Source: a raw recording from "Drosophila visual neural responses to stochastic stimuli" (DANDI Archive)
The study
The authors altered ion channel expression in single cell types of the fly motion-detection circuit and imaged neurons by two-photon microscopy while living flies viewed visual stimuli. T4 (light edges) and T5 (dark edges) are direction-selective cells; T4 receives excitation from Mi1 and Tm3 and inhibition from Mi4 and CT1.

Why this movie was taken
It is one of many recordings, from manipulated flies and genetic controls, made to compare visual responses; it was not chosen for its content and may be uneventful. This female overexpresses the potassium channel slowpoke in Mi1; the imaged cells are T4 and T5 in the optic lobe, expressing GCaMP6f (brighter when calcium rises). Left panel: fluorescence at fixed contrast. Right panel: dF/F against each pixel's 25th percentile in this clip, -37.4% (black) to +317.1% (white), dim pixels damped. The clip covers 0 to 59.69 s in 195 frames, about 0.31 s apart, each averaging 4 raw frames (stated rate 13 Hz; the series header says 3 Hz, taken as an error). It is only the first 780 of 12762 raw frames. Frames appear already motion-corrected, so black margins and jumps can occur; horizontal stripes or uniform flicker are probably stray stimulus light. Stimulus content and times, scale and orientation are not stored.

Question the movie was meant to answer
When and where does T4/T5 calcium change during the session in a fly with altered Mi1, and how does the timing of input neurons relate to the speed tuning of motion detection?

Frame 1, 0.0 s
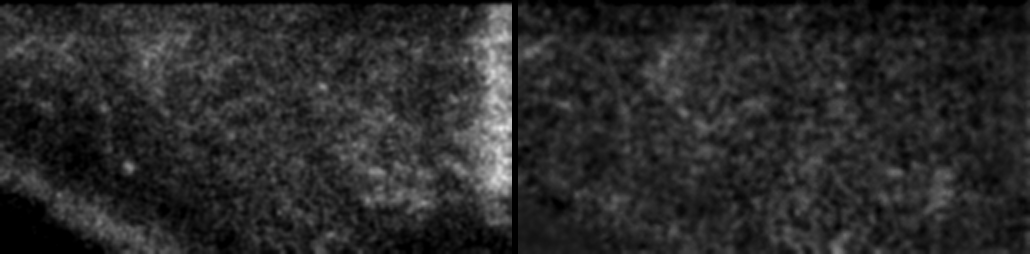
T4 and T5 cells are the fly's first strongly direction-selective neurons for light and dark edges. T4 dendrites in the medulla combine excitation from Mi1 and Tm3 with inhibition from Mi4 and CT1, and the relative timing of these inputs helps set which direction and speed the cell prefers. T5 does the equivalent for dark edges using other inputs, and both send axons to four direction-specific layers of the lobula plate. In this fly Mi1 makes extra Slowpoke, a calcium-activated potassium channel that should repolarise the cell faster and so probably shortens or weakens the excitation reaching T4. Mi1 carries no reporter, so any effect must be read through GCaMP6f in T4 and T5, where calcium summarises the integrated input.

At the start these cells appear to be near rest. Diffuse, low GCaMP6f fluorescence fills what is probably neuropil of fine, intermingled processes, and dF/F is low and grainy, with only faint patches that photon noise could explain. The brighter strip along one edge of the tissue shows no matching dF/F rise, so it reflects high baseline fluorescence or stray light rather than activity. T4 and T5 cannot be told apart here, and no layer can be assigned with confidence.

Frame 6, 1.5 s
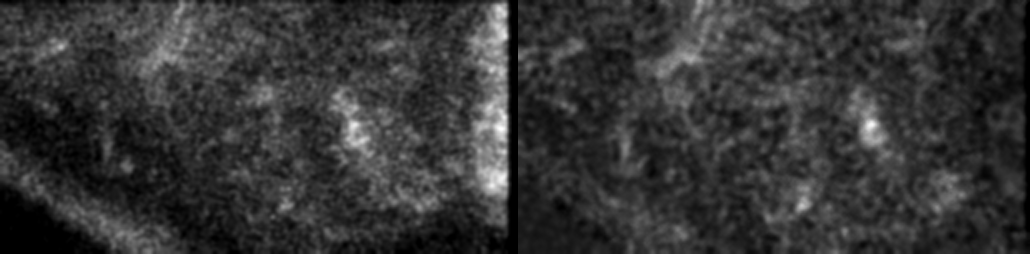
Small groups of T4/T5 processes are now taking in calcium one after another, so the population is responding locally rather than all at once. A patch near the bright edge strip flares at 0.3 s, loses about half its signal by 0.6 s and is weak by 0.9 s. A neighbouring cluster emerges clearly from about 0.9 s and is strongest at 1.5 s, while a smaller spot nearby stays raised from 0.6 s. The faint patch I put down to possible noise at 0.0 s lies where the first flare arose, so it was probably its onset.

T4 and T5 are retinotopic, so staggered patches would fit local contrast changes or an edge crossing different receptive fields, but two sites do not establish a travelling wave. The quick fade suggests brief input, since GCaMP6f itself decays over hundreds of milliseconds. Stray light would not produce such separate time courses. The curved fibres that brighten by 0.6 s may be active too, though tissue movement could have brought them into focus.

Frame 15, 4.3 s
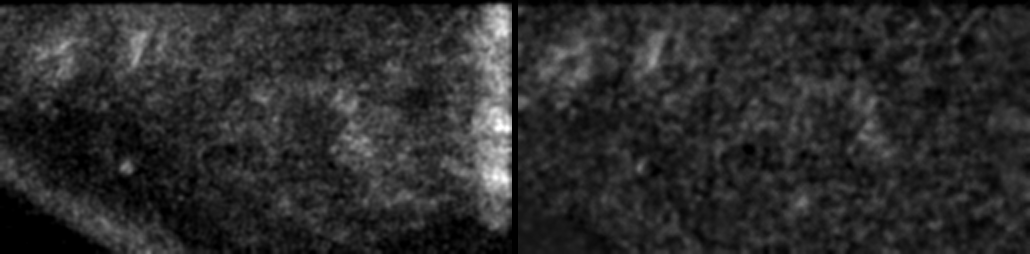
The active T4/T5 processes are mostly returning toward rest, after calcium rose at several neighbouring sites in turn. The cluster that was strongest at 1.5 s stays high at 1.8 s, when a smaller spot and a patch nearer the bright strip also strengthen. By 2.5 s the response forms a broken arc, with a second patch on the side away from that strip; this patch is still clear at 3.1 s while the first cluster weakens. Both dim through 3.7 s, leaving only traces at 4.3 s.

This decline takes about two seconds, longer than GCaMP6f decay after one brief event, so input probably continued or recurred as different receptive fields were stimulated. The order hints at spread away from the strip, but too few sites are involved to infer a motion direction or an Mi1 effect.

The thin fibres at the far side sharpen at 3.1 and 3.7 s but blur at 3.4 s, which favours focus shifts over calcium there.

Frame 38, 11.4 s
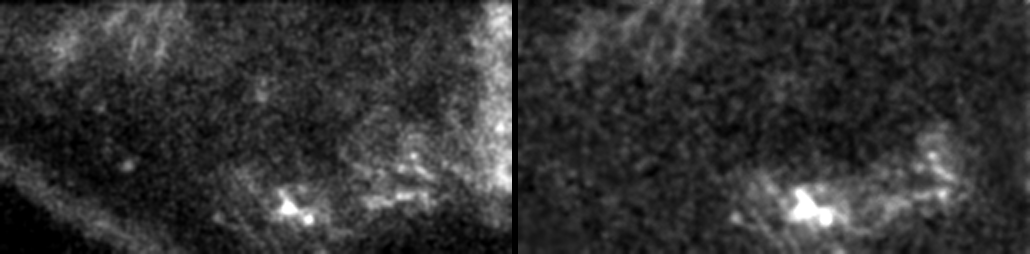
T4/T5 processes along the neuropil margin are now being driven hard, probably by a visual feature entering the receptive fields mapped there. The first arc of patches flickers weakly through 8.0 s and brightens once more around 9.2 s. Near the bright strip a margin process lights up at 9.5 s and is a hook by 10.2 s; a thin row farther along the margin strengthens from 10.8 s. By 11.4 s part of that row saturates the dF/F scale, the hook has given way to branched fragments and the old arc has nearly gone.

Strong local drive could open voltage-gated calcium channels in a few retinotopic cells, giving this compact flare. An isolated spot outside the active area stays sharp and nearly fixed throughout, so brain movement can explain only a small part of the change.

Faint light outside the tissue also climbs from about 9 s, as stray stimulus light would if the screen were brightening. A spreading light edge would favour T4, the cell Mi1 feeds, over T5, whose main inputs are other cells (PMC12548851). That assignment remains a guess, because the reporter marks both types.

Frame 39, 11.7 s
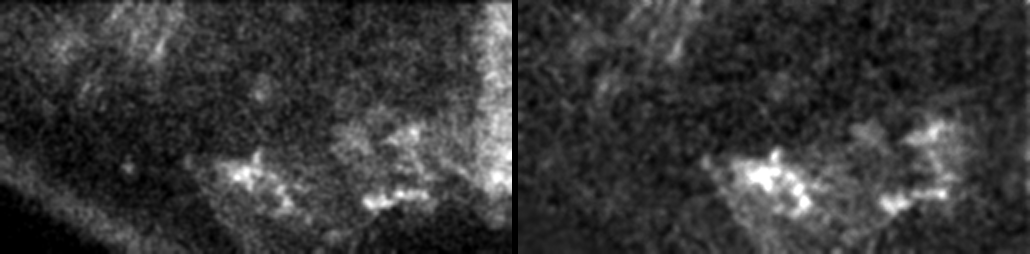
The T4/T5 response is advancing into the neuropil, as if drive were passing from columns at the margin to their deeper neighbours. The compact flare has become a larger irregular cluster deeper in, with a string of bright beads running back toward the margin; one bead overlaps the old flare, but the flare's smaller lobe has gone dark. Nearer the bright strip the upper fragments broaden and a faint patch appears beyond them, while a lower branch stays in place and strengthens.

Two isolated spots elsewhere hold position, and the tissue edge has hardly shifted, so the whole field did not slide. New sites switching on ahead while those behind dim is the better explanation, and it fits an edge crossing successive receptive fields. Each site glows for roughly two frames here, so fresh and fading beads share the same image. The beads may be varicosities or terminals, where calcium could be truly high. A small local tilt could still change which beads are sharp.

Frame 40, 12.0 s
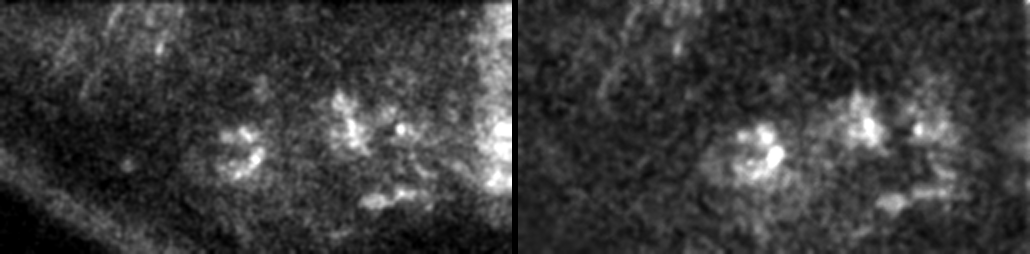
T4/T5 activity takes another step deeper, now clearly along two bands, one near the bright strip and one farther from it. In the far band the bead string gives way to a smaller broken ring of bright varicosity-like spots set deeper in the neuropil. In the near band the patch that was faint at 11.7 s brightens to a compact, near-saturated core. Behind it, the upper fragments shrink to one spot and the lower branch at the margin dims in place, probably as its calcium clears.

Both bands have advanced by a similar distance in the same direction, while the isolated spots and the tissue edge stay put. That favours drive reaching successive columns over a slide or a change of plane. The optic neuropils keep a retinotopic map (PMC5435463), so a moving edge should recruit neighbouring columns in just this order. The background outside the tissue has continued to brighten, which would suit a light edge and T4, though the stimulus itself is not recorded here.

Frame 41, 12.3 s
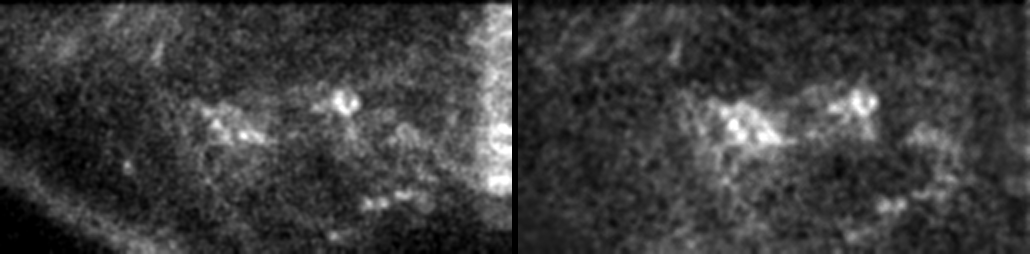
The T4/T5 response keeps moving deeper in both bands, with columns nearer the margin falling silent behind it. In the far band the broken ring of varicosity-like spots becomes a wedge of smaller beads farther in, with faint threads trailing toward the margin. In the near band the bright core at 12.0 s is replaced by a compact ring with a dark centre at the patch's deeper end, which could be a terminal or a looped neurite.

The steps since 11.4 s have been similar in direction, and in the far band in size, so the pattern is a travelling response rather than repeated activity in one place. The spots left behind lose most of their signal within about two frames, a pace that brief drive followed by GCaMP6f decay can explain.

Near the strip, the spot fades to diffuse haze and the lower branch thins into beads, so drive there is waning. An isolated spot outside the active area stays put and shows little dF/F, making it a useful landmark: the tissue is steady while the activity moves.

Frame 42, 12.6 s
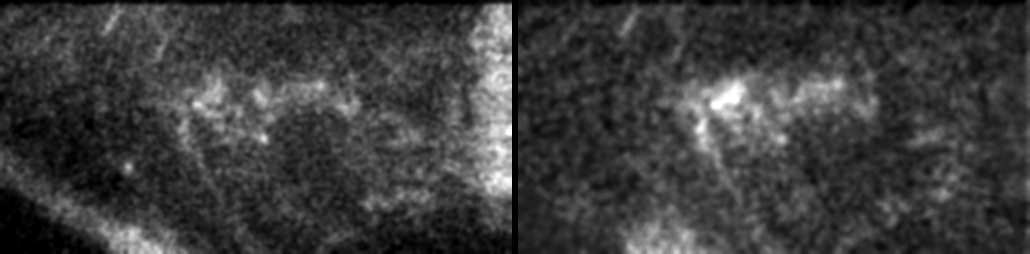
The T4/T5 response is fading in the band near the bright strip but is at full strength in the band farther away, where it is still advancing deeper. The wedge of beads gives way to an elongated, near-saturated body; raw fluorescence there is only moderate, so a low local baseline probably exaggerates its dF/F. A thin, beaded process runs back from beside this body, where only faint threads showed at 12.3 s. It could be an axon or a fibre to a cell body.

The near band's ring dissolves into a diffuse band and the beaded branch at the margin nearly vanishes, so drive has probably left those columns. Unequal strength in the two bands may mean that they hold different mixtures of T4/T5 subtypes, but no layer can be assigned.

The landmark spot is sharp and fixed, so movement is not the main cause of this redistribution. A stretch of outer tissue margin brightens at the same time, well away from the advancing response; its cause is unclear, and it is not obviously neural.

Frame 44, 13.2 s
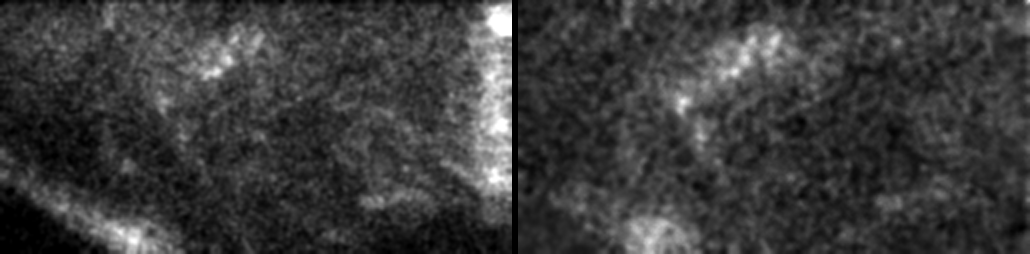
The T4/T5 response continues toward the deep field edge along the far band, leaving only faint activity near the bright strip. The elongated body is still near saturation at 12.9 s, and by 13.2 s it is replaced by a dimmer chain of beads deeper in the neuropil, with a very faint counterpart in the near band. This extends the same march from the margin at much the same pace, so newly driven neighbouring columns explain the displacement better than tissue tilt.

A spot on the beaded process behind the front stays bright through 12.9 s and then weakens in place, as calcium clearance would predict after an edge has passed. The landmark spot dims at 13.2 s but remains close to its place, so a slight focus change may blur the chain without moving it.

The outer tissue margin peaks at 12.9 s and is still well above its resting level at 13.2 s. It has no matching advance, and is probably not part of the neural response.

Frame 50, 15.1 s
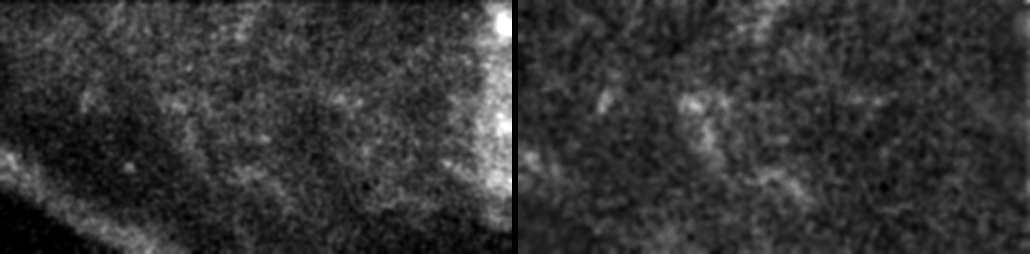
The travelling T4/T5 response reaches the deep field edge and leaves view, and a slower, stationary response then begins behind it. The chain becomes a compact, near-saturated cluster at 13.5 s, narrows at the edge by 13.8 s and is much dimmer by 14.2 s. Activity has thus crossed the far band from margin to deep edge in about 2.5 s, with each site bright for only about 0.6 to 0.9 s. That is what T4/T5 columns should do as an edge passes their receptive fields in turn.

Light outside the tissue rose during the crossing and stays high afterward, so the screen probably became brighter. A light edge is therefore likely, and T4 probably carries much of this response, although T5 cannot be excluded optically.

From 14.5 s a weaker patch appears in the middle depths of the far band, broadening by 15.1 s into a faint, broken arc reaching toward the margin. It does not travel as the earlier front did, so it may reflect sustained input or drive to other cells rather than the same edge.

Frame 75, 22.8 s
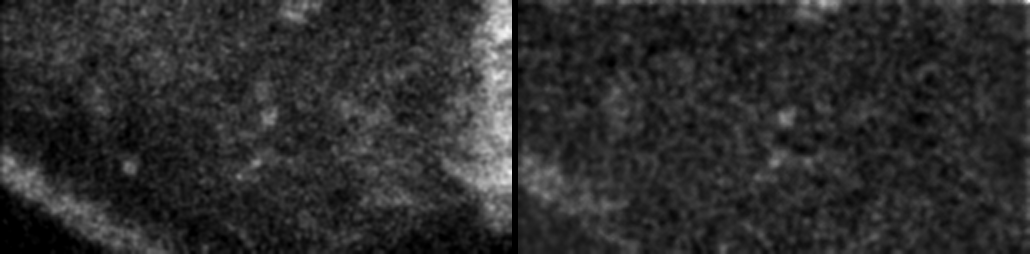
The T4/T5 population went through another slow rise and fall in calcium, this time at fixed sites rather than as a moving front. The faint arc of 15.1 s strengthened by 16.3 s at its two ends, with small beads also lighting up toward the bright strip. The end farther from the strip was weaker by 17.5 s, while the beaded cluster stayed raised. Both persisted dimly at 19.1 s and were near baseline by 20.3 s.

The landmark spot holds position, and the clusters stay in roughly the same places, which favours calcium over tissue movement, although brightening of the outer margin at 16.3 and 17.5 s shows that it too changes. A response lasting seconds suggests that input continued or recurred across several columns, since GCaMP6f clears faster. Background light stays high, so this probably occurred under a bright screen, but what drove it is unknown.

After a quiet stretch, two small spots and a patch at the field edge appear at 22.8 s. They could be new local responses or processes moving into focus.

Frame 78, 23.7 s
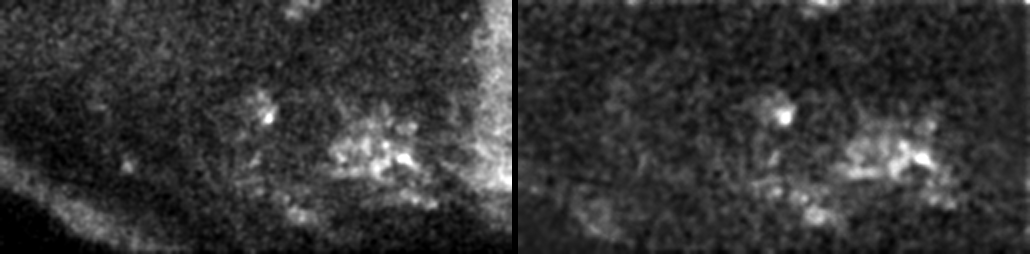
T4/T5 activity is again starting at the neuropil margin and spreading deeper, like the advance from 11.4 to 13.8 s. A patch at the margin and a thin process nearer the bright strip appear at 23.1 s. By 23.4 s the margin signal lies slightly to one side of that patch, and a central spot has strengthened. The largest group, between this spot and the strip, is only faintly raised at 23.4 s, then becomes a dense set of bright varicosity-like beads at 23.7 s while the margin patch fades in place.

The landmark spot stays put, and both the central spot and the brightest bead of the large group intensify where they were already faintly visible. Drive therefore explains these rises better than drift, and the central spot at 22.8 s was probably an onset. This time the band near the strip is recruited more densely than the far band, so the stimulus may favour a different set of cells. The order fits another edge crossing the same receptive fields in the same sense, though its direction in the visual field is unknown.

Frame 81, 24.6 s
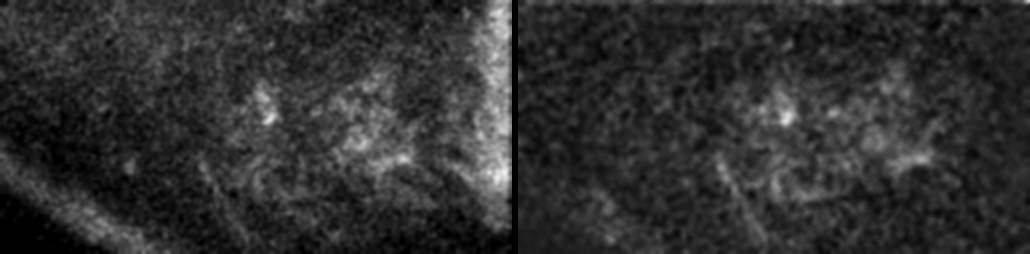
The T4/T5 processes are clearing calcium behind a response that is still creeping deeper. In the large group at 24.0 s the beads nearer the margin have faded, while others brighten on the deeper side, as expected if drive has moved to the next columns. By 24.3 s the group is a diffuse haze, and by 24.6 s only weak traces remain. Its brightest bead dims stepwise in nearly the same place over about 0.9 s, as expected for calcium removal plus GCaMP6f unbinding once input falls.

The central spot outlasts the group, staying bright through 24.3 s before weakening, so its drive probably lasted longer or recurred. Sites therefore differ in duration as well as onset.

Stray light outside the tissue is now falling, having stayed high since about 14 s, so the screen is probably darkening. A dark edge would favour T5, which responds to brightness decrements (PMC5582866). A thin, straight neurite begins to show at 24.6 s in both fluorescence and dF/F; it may have drifted into focus or carry calcium of its own.

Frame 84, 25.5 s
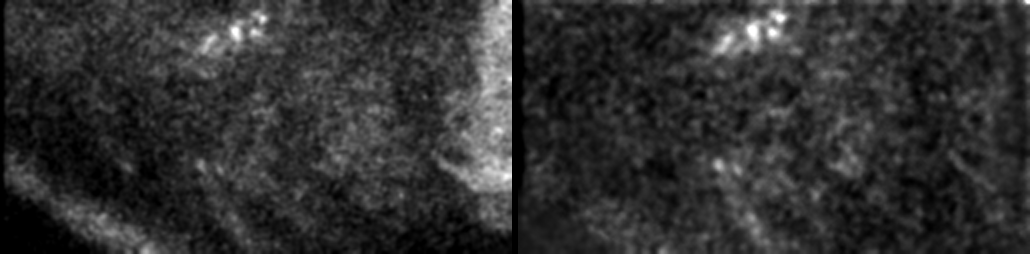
The T4/T5 response that began at the margin around 23 s has probably now reached the deep field edge. At 25.5 s a row of four or five near-saturated, varicosity-like beads appears there, where only diffuse haze was visible at 25.2 s. They are bright in raw fluorescence too, so low baseline alone does not create the rise. The margin flare at 23.4 s, the central spot that ended by 24.9 s and this row follow the same order and nearly the same pace as the earlier crossing, but with wide gaps between active sites.

Such gaps could mean that only some columns or cell subtypes in the far band respond well to this edge. Falling background light suggests that it was a dark edge, which would favour T5, whose main inputs do not include Mi1 (PMC12548851).

A correction margin appears at 25.5 s, and the straight neurite broadens and breaks into beads, so the brain moved slightly. The landmark spot stays nearly fixed, however, and a small shift cannot carry a bright row across this distance.

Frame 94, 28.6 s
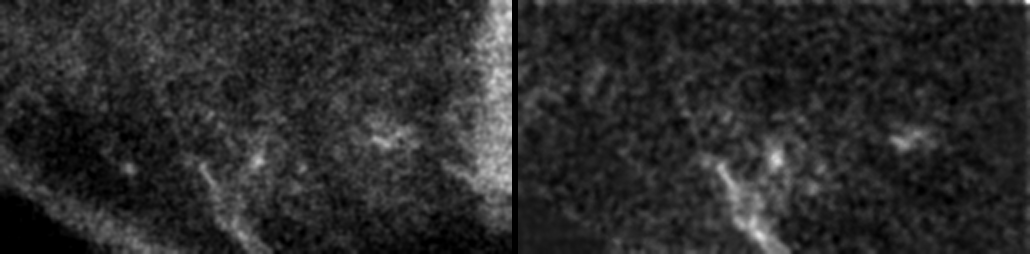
The T4/T5 response leaves through the deep field edge, and after about a second of quiet, slower responses begin at fixed sites nearer the bright strip. The beaded row dims by 26.2 s, is a trace at 26.5 s and is gone by 27.1 s. It shifts toward the edge as it fades, continuing the same advance, so the front has probably moved on to columns out of view. Background light has settled at a low level, as after a dark edge.

A spot beside the straight neurite grows from faint haze at 27.7 s, and a patch near the strip is distinct by 28.3 s; both are clear at 28.6 s while the landmark spot holds still. Near-simultaneous onset at separate sites, without travel, suggests shared or sustained drive rather than a passing edge.

The neurite brightened gradually from 24.6 to 25.8 s and has held its level. The landmark shows no matching change, so calcium in the neurite is a fair alternative to focus. At 28.0 s it appears forked, so a second fibre has probably entered the plane or become active.

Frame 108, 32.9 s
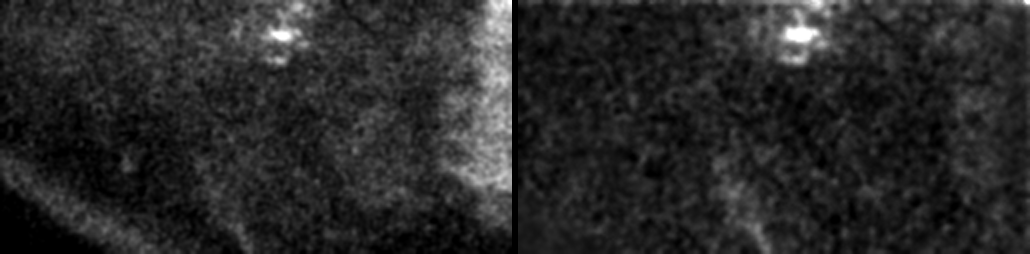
The T4/T5 processes finish one slow, distributed response, and then a different group at the deep field edge is driven hard. The spot beside the neurite and the patch near the bright strip stay raised through 30.2 s and fall by 30.8 s, while a diffuse patch on the side away from the strip rises by 29.2 s, holds until about 31.4 s and is nearly gone by 32.3 s. These offset time courses, with the landmark spot steady, fit separate columns or cells receiving input at different times. The neurite also fades between 31 and 32.3 s, so some of its signal may be calcium. Rises lasting two seconds or more imply sustained or repeated drive.

At the deep edge a signal appears at 32.6 s and becomes a saturated cluster with smaller neighbouring beads at 32.9 s. It is bright in raw fluorescence and compact, as expected for strong calcium entry into a few terminals, and recalls the row at 25.5 s, though shared identity is unproven. The landmark softens at this moment, so a depth shift may contribute.

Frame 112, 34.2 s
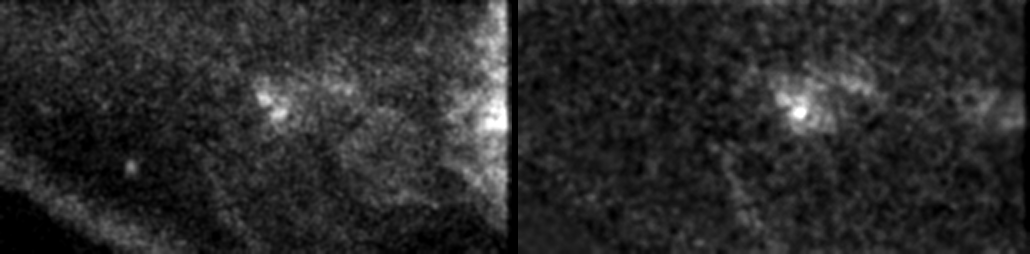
Calcium is now passing through neighbouring T4/T5 processes in sequence, from the deep field edge toward the centre, the opposite sense to the crossings around 12 and 24 s. The saturated bead of 32.9 s stays bright at 33.2 s, while the weaker bead beside it saturates and a web of finer processes lights up around them. Both have dimmed by 33.5 s. A separate bead farther from the edge leads at 33.8 s, and a compact one beyond it flares at 34.2 s over a diffuse wing that extends into the band near the strip.

Each site brightens and fades nearly in place, which fits a visual edge moving back across the retinotopic map. Background light is rising again, so this is probably a light edge, with T4 favoured. Response in both senses suggests that cells with different direction preferences share this view.

The landmark spot is dim until 33.8 s and correction margins appear, so movement may select which beads are seen, but it returns sharp at 34.2 s as the advance continues. A terminal-like spot beside the bright strip flares at 33.2 s and decays gradually, probably a separate response.

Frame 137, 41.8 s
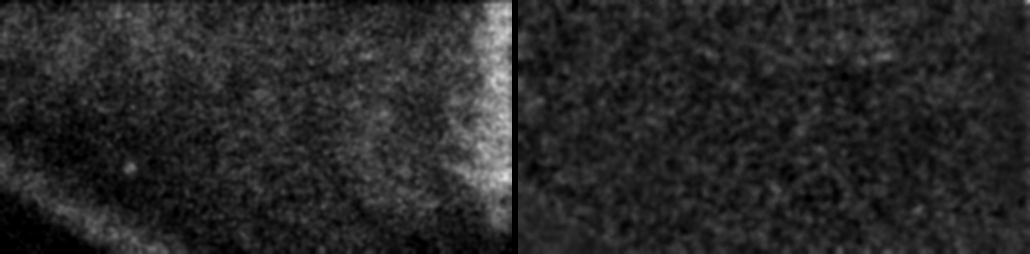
The T4/T5 population completes its sweep at the neuropil margin, then falls nearly silent, probably because nothing is moving across its receptive fields. From the compact bead of 34.2 s, activity passes to a forked bright patch nearer the strip at 34.5 s, a diffuse group at 34.8 s, scattered processes closer to the margin at 35.1 s, and a broken row of varicosity-like beads along the margin at 35.4 s. The passage from deep edge to margin took about 2.5 s, close to the time taken in the other sense from 11.4 to 13.8 s.

By 36.6 s most of the row has cleared, with one small process still raised in place, which suits calcium removal after input ends. From 38.2 to 41.8 s dF/F stays near baseline, apart from a weak spot deep in the near-strip band around 40.0 s.

Background light stays high through this quiet, so a steady bright screen alone probably drives these cells little, as expected for motion detectors that need a change in contrast over space and time. Silence here cannot be attributed to Slowpoke in Mi1.

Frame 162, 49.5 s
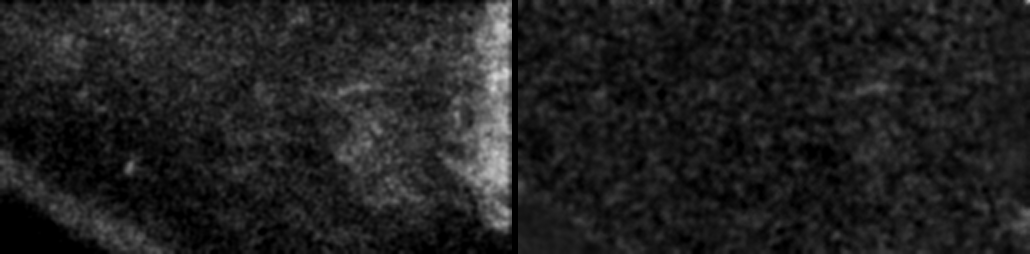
A short sweep of calcium crosses part of the T4/T5 band near the bright strip, then the population returns to quiet. A faint deep patch at 42.8 to 44.0 s comes to little. At 46.8 s a compact bright group appears at mid-depth; by 47.1 s activity has spread into branched, beaded processes toward the margin, at 47.4 s the strongest signal lies nearer the margin, and by 48.3 s little remains. The travel is from deep to margin, as at 33 to 35 s, while the far band stays almost silent.

Background light falls around 47 s after several bright seconds, so this is probably a dark edge, favouring T5. The far band responded strongly to the earlier light-associated sweep in this sense, so the bands may hold different proportions of T4 and T5, or of direction subtypes.

The landmark spot holds position, although a correction margin shows slight movement. A thin process appears in the near band from about 48.6 s and remains at 49.5 s; it may be a fibre in focus or weak sustained calcium.

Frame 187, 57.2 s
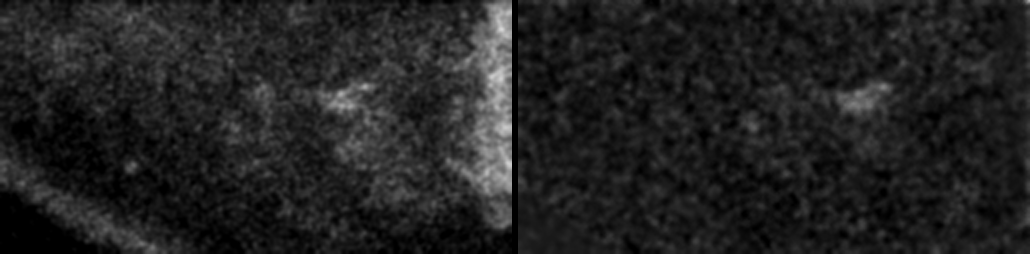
A local group of T4/T5 processes is taking in calcium again, and one part of it stays active for more than a second after the rest has cleared. At 54.8 s a branched, beaded group rises in both raw fluorescence and dF/F, in the same near-strip band as the 47.1 s burst. Its lower beads peak at 55.4 s and are gone by 56.0 s, whereas the upper patch peaks around 55.1 to 55.7 s and holds most of that level through 57.2 s. Different durations within one group suggest that neighbouring columns received input of different length, or that the upper one was driven again, since GCaMP6f would otherwise have decayed.

The thin process I saw at 49.5 s stays put to about 52.9 s, fades by 54.2 s and lies where the upper patch arises, so it may belong to the responding cells. A short process far from the strip appears at 53.5 s and could be brief activity or drift.

The landmark spot holds position, and nothing travels across the map. These rises are well below the earlier saturated flares, so drive is probably modest and may not come from a moving edge.

